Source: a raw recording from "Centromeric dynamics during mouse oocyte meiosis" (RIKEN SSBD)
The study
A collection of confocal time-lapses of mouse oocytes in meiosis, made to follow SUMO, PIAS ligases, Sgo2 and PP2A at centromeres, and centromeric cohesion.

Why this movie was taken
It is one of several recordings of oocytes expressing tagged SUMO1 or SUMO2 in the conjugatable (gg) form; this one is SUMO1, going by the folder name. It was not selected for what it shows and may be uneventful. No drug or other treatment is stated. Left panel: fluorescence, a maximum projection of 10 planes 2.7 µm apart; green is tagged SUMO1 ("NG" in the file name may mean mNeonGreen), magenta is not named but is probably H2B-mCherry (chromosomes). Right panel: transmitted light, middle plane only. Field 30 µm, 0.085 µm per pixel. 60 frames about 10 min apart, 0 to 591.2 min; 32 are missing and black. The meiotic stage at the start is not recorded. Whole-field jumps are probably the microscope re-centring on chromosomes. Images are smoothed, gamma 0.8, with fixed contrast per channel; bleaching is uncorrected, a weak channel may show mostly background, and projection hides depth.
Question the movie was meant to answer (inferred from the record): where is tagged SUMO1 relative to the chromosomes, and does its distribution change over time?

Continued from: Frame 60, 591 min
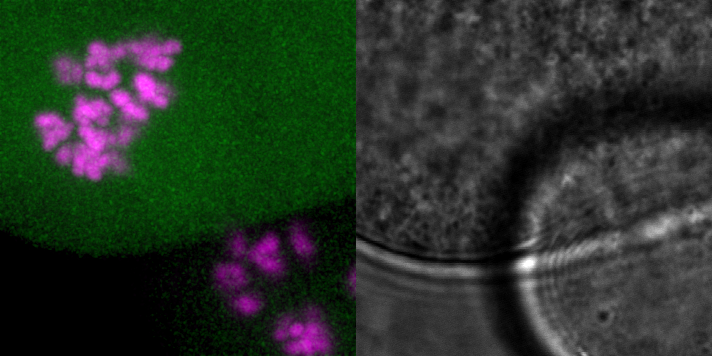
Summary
In meiosis I, microtubules pull on bivalents (homologues held together by chiasmata and arm cohesin) until separase cuts that cohesin. Protected centromeric cohesin keeps sister chromatids paired for meiosis II. At 0 min the oocyte was probably at nuclear envelope breakdown: condensed bivalents still lay inside a sharply bounded SUMO1-filled nucleus, whose contents leaked and whose rim broke up by 40 min. The bivalents spread, and by 170–240 min were compact, two-lobed bodies, still changing neighbours as attachments were probably being corrected. A shared axis became clear at 271 min, and the bivalents gathered into a loose belt by 341–381 min. Homologues separated between 401 and 431 min. The retained set clumped by 451 min, took up SUMO1 at about 461–491 min, and loosened by 501 min without visible decondensation. From 521 to 591 min its probable dyads rearranged in prometaphase II, without forming a plate. A second condensed set, probably in the first polar body, came into view at 581 min.

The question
Yes, SUMO1's distribution changes with stage. At 0 min it is nuclear, about four times the cytoplasm, and enriched on chromatin; by 20 min it has left the chromatin and is leaking out. At 170 min it forms bodies mostly around the bivalents, a ring and a compact body remain at 220 min, and none is left at 240 min. From 170 to 381 min a diffuse cloud marks the spindle region, about twofold at first and weaker later, stretched along the spindle axis at 341–381 min; a similar cloud surrounds the dyads from 531 min. The cloud coincides with an organelle-poor zone, so it may reflect free protein filling space as well as spindle binding. SUMO1 appears on the clumped chromosomes at 461–491 min, up to about 1.8 times their surroundings, and fades by 521 min. Bivalents and dyads show no lasting, general centromeric enrichment. That does not exclude weak or brief centromeric conjugation: there is no centromere marker, planes are widely spaced, free and conjugated SUMO1 are not distinguished, and 32 frames are missing.

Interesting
1. SUMO1 bodies arose after the nuclear rim broke up and vanished before stable alignment. Confidence that they are transient is high, because three other SUMO1 oocytes also gain and lose them in prometaphase I; the one SUMO2 oocyte checked shows far fewer. They may be pore-bearing membrane with SUMO1-modified RanGAP1, which occurs at pores and annulate lamellae in other cells (PMC4671610), or assemblies with PML, which gathers with SUMO around mouse oocyte chromosomes (PMC9194678), or microtubule-organising centres. Test with RanGAP1, nucleoporin, PML and pericentrin markers, finer z-steps, and a non-conjugatable SUMO1.

2. SUMO1 appeared briefly on the retained chromosomes between the divisions. Confidence is moderate: equally bright metaphase chromosomes show no such signal, and one other SUMO1 oocyte and one SUMO2 oocyte show it, but two further SUMO1 oocytes do not. It may reflect conjugation, or envelope proteins binding chromatin, as CDK1 activity dips. Test with a non-conjugatable SUMO1, lamin or nucleoporin markers, and 2 min sampling through telophase I.

3. Oocyte haze climbs from anaphase to the end, roughly fourfold, but is only about a third as strong in the probable polar body. Confidence in the rise is high, since the other oocytes examined brighten over the same stages; its cause is unknown. Continued translation of the tagged protein, or less degradation, would fit, and depth could affect the polar-body comparison. Test with full-volume imaging, an inert co-expressed fluorescent protein and a translation inhibitor.

